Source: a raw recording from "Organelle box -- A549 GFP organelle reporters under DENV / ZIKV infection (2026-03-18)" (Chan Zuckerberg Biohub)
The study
Live A549 human lung adenocarcinoma cells, each well carrying one GFP-tagged organelle marker, were imaged in 3D every 6 h on a spinning-disk confocal, in two uninfected wells, one Dengue-virus well and one Zika-virus well. The collection allows a marker's appearance to be compared with and without virus.

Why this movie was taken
It is one field of an uninfected control well (B1); the MAP4 set has 18 uninfected, 9 Dengue and 9 Zika fields. Left: GFP-tagged MAP4, a microtubule marker, as a maximum projection that may not span the cells' whole depth. Right: label-free phase reconstructed from brightfield, one plane of the same field. Scale 0.353 µm per pixel. Only 4 frames, at 0, 6, 12 and 18 h after the first; in infected wells filming began a few hours after virus was added. Cells can move, divide or detach unseen between frames. Fluorescence is shown with gamma 0.7 and fixed contrast, and the brightest parts can saturate; bleaching, drift and focus are uncorrected. Fields of one well may overlap and are not independent replicates. The field was not chosen for what it shows.

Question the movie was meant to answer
Without virus, how do the MAP4 signal and the cells' shape, number and arrangement compare across the four time points?

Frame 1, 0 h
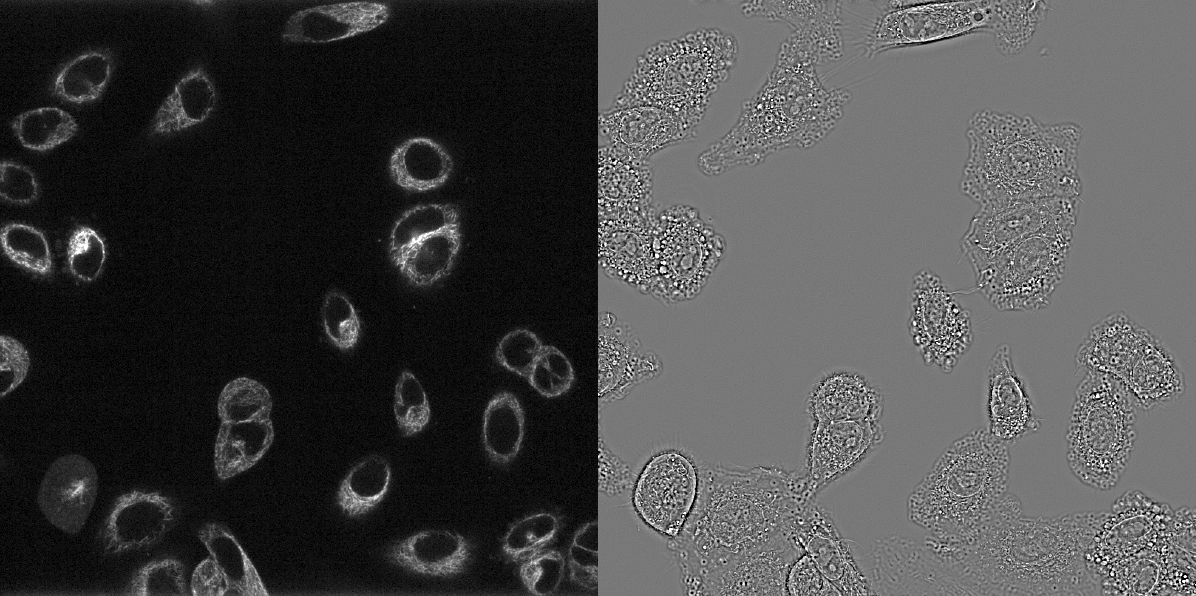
These A549 cells are lung adenocarcinoma epithelial cells, and GFP-MAP4 reports their microtubules. MAP4 binds along the microtubule lattice and stabilises it, supporting the tracks that position organelles, carry vesicles and help shape the cell. Dengue and Zika remodel the perinuclear cytoplasm in other studies, so this uninfected well tests how much microtubules and cell arrangement change through growth, division and migration alone.

Most cells are in interphase: MAP4 forms filamentous baskets around nuclei that exclude it. In several cells the network thickens on one side of the nucleus, probably where microtubules converge near the centrosome and Golgi. Phase shows cell bodies spreading well beyond these baskets; the thin margins may hold fewer microtubules or lie outside the projected depth, so MAP4 does not outline the whole cell here.

One rounded, sharply bordered cell at the lower left is probably in mitosis. Its MAP4 is diffuse throughout, with no excluded nucleus and a small bright focus that could be a spindle. Mitotic phosphorylation is known to weaken MAP4's microtubule binding, which would fit the haze.

The population is subconfluent, in small islands and close pairs, some perhaps recent sisters, leaving open substrate for spreading and proliferation.

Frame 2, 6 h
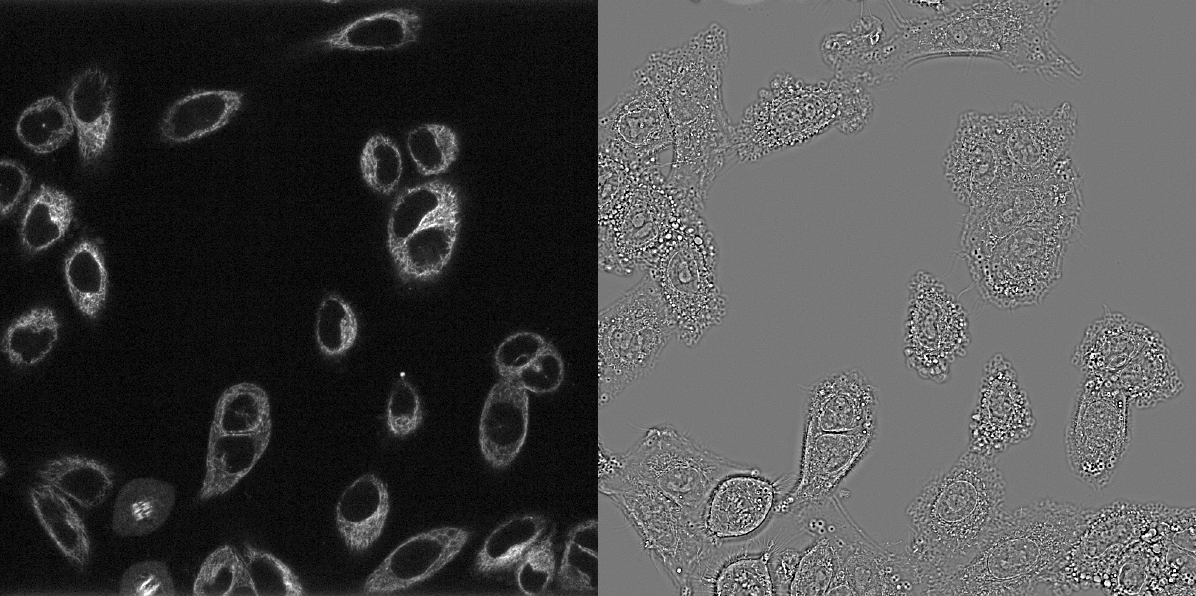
The population is proliferating while its interphase cells reorganise their microtubules. The rounded cell from 0 h has probably divided: two flat, elongated cells with filamentous MAP4 now lie side by side near its former place, though division itself fell between frames. In the right-hand island, one large cell also appears to have given way to two, probably its daughters: a nucleus of about 130 µm² is replaced by two of about 90 µm².

Two neighbouring lower-left cells, probably interphase cells at 0 h, have now rounded up. MAP4 marks short, near-parallel bundles within a dim cytoplasmic haze, as expected of spindle fibres assembled after the interphase array is dismantled. This strengthens the mitotic reading of the 0 h cell, but the exact stage is unclear.

In the upper left, the cell beside the open space has apparently moved its thickest network to the opposite side of its nucleus. The nucleus is longer and larger, but the cell is not: phase shows that the process it held toward the gap has mostly withdrawn, so it is probably repolarising. The closely paired right-hand cells keep their dense shared band, so remodelling is uneven between cells.

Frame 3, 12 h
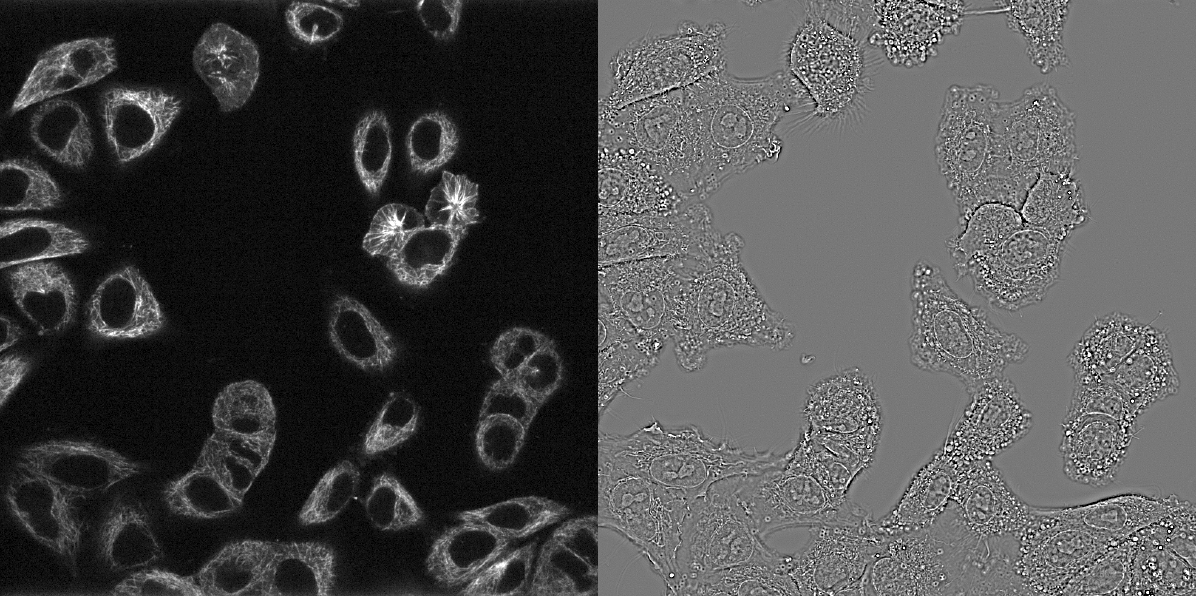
The population keeps cycling, with several divisions probably completed since 6 h. In the right-hand island, one of the closely paired cells has probably just divided: beside the remaining interphase cell lie two small cells with MAP4-bright microtubules radiating from a focus. This fits arrays regrowing from centrosomes after mitosis, when MAP4 is known to regain microtubule binding. Two small cells lower down, with a MAP4 dot between them, are probably sisters joined by a midbody. The lower cell of the central pair and the large oval cell of the lower right-hand cluster also seem to have divided: each now shows two smaller nuclei with a boundary between them in phase.

The two rounded lower-left cells are gone. Flat cells with interphase networks occupy that area, suggesting they completed mitosis, though their daughters cannot be traced with certainty. Near the top, another cell shows two opposed fans of MAP4 bundles in haze, about 11 µm apart, and fine retraction fibres in phase, so it is probably in mitosis.

Some cells along the left-hand gap, and the lone central cell, have spread into open substrate. MAP4 also fills more of most cells, but much of that may be imaged depth: MAP4 area rises by about half while cell area in phase rises about 15%, and other fields show a similar step at this time.

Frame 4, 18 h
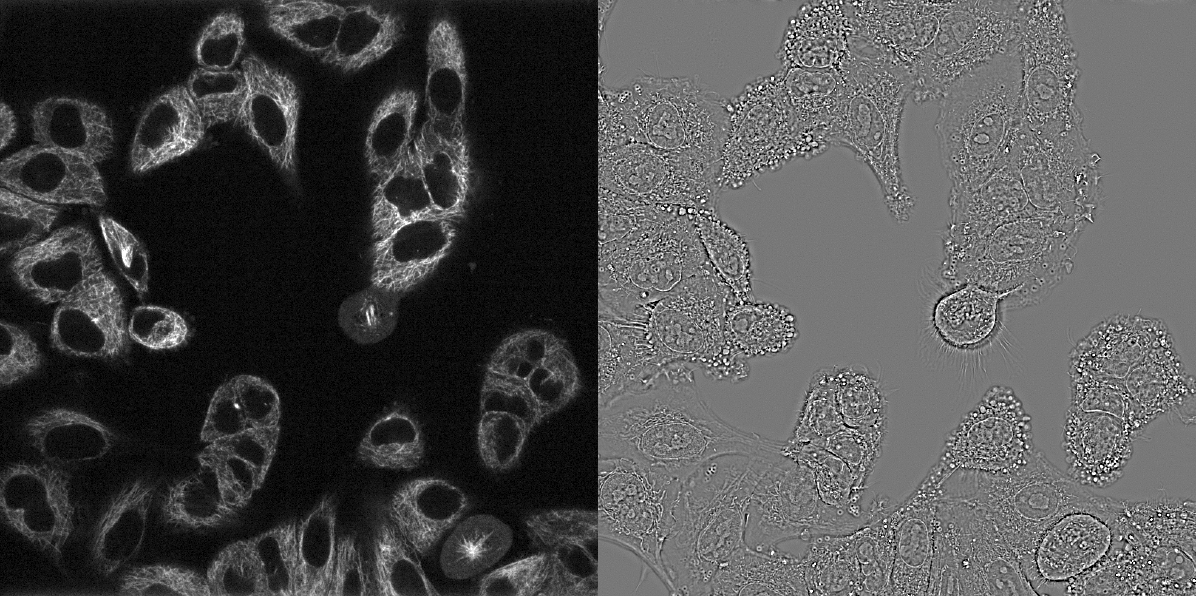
The uninfected population is still proliferating, and its islands are filling in. In the right-hand island, the two small cells with radial MAP4 at 12 h have probably rebuilt interphase networks: flat cells with filamentous baskets now occupy that region, and the island has elongated until it touches the upper group. In the central chain, the top cell has probably divided too: two nuclei of about 75 µm² lie either side of a boundary, with a MAP4-bright dot between them that may be a midbody.

Just below the right-hand island, the lone interphase cell of 12 h has probably rounded into mitosis. MAP4 marks short spindle-like bundles in a dim haze, and phase shows retraction fibres anchoring the cell to the substrate. Another rounded cell at the lower right has a single MAP4 aster, probably an early spindle or one viewed near its pole.

Along the left-hand gap, two small, MAP4-bright cells have appeared. The former edge cell is probably not their parent: a spread interphase cell with a nucleus of the same size (about 177 µm²) lies some 16 µm from its old position. They may have come from another division or migrated in. Near the top, two small cells pressed together with a straight border are probably daughters of the 12 h mitotic cell; a third beside them extends a long process into the gap. MAP4 therefore keeps cycling between network and spindle, with no general loss of the interphase array.

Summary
Uninfected A549 cells keep two MAP4 states in circulation. In interphase, MAP4 decorates a filamentous basket around a nucleus that excludes it. In mitosis, it marks short spindle-like bundles or an aster within diffuse haze, consistent with the known fall in MAP4's microtubule affinity on mitotic phosphorylation [PMC7479186]. At 0 h small, separated islands contain mostly interphase cells and one probable mitosis. By 6 h that cell has probably given two flat cells, another has divided in the right-hand island, and two neighbours have rounded with spindle-like bundles. At 12 h two small cells carry radial arrays, probably regrowing after division; a dot between another pair suggests a midbody, cells in the central chain and lower right-hand cluster have probably divided, and a cell near the top appears mitotic. At 18 h interphase networks occupy most of these regions, the top of the chain has probably divided, and two other cells are probably mitotic. Some edge cells meanwhile spread into the open substrate. The right-hand island touches the upper group by 18 h, so its elongation may reflect merging and migration as well as division.

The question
The movie answers this partly. Visible cells rise from roughly 29 at 0 h to the mid-40s at 18 h by approximate count, through probable divisions and perhaps cells entering the field. Cell-covered area in phase grows from about 49% to 69% of the field, slightly less than in proportion to cell number. Islands enlarge and some join, but a central gap remains; rounded cells occur in every frame. Interphase MAP4 stays filamentous. Its area more than doubles (about 15% to 34% of the field), so its networks look broader, but this is not simply cell spreading. MAP4 area steps up by about half between 6 and 12 h, and its share of cell area also rises then in three other uninfected fields, across both control wells, and in one Dengue and one Zika field. A shared change in imaged depth is the likeliest cause, though a common cell response is not excluded. Six-hour gaps hide divisions and identities, and one field cannot make a virus comparison.

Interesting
1. In the central chain and lower right-hand cluster, MAP4 strands separate several crowded voids. Phase shows separately outlined nuclei with boundaries between them in the chain, favouring tightly packed sisters. One cluster cell has two or three voids at 12 and 18 h but apparently a single nuclear outline, so filaments may cross above or below one nucleus in the projection, or the nucleus may be lobed. DNA and membrane labels in 3D would distinguish these.

2. The probable mitotic cell near the top at 12 h has two opposed fans of MAP4 bundles about 11 µm apart, with scattered short bundles and dark patches between. A forming or tilted bipolar spindle is likeliest; a multipolar one is not excluded. Centrosome and chromosome labels, imaged every few minutes, would decide.

3. At 0 and 6 h, phase shows a fine thread between the lone central cell and the right-hand island; it is not seen at 12 h, and at 18 h a probable mitotic cell near that place contacts the island. The thread could be a retraction fibre, a persistent cytokinetic bridge or a nanotube-like link. It is moderately clear, its identity unknown. Actin, tubulin and midbody staining, plus dye transfer, would test continuity.

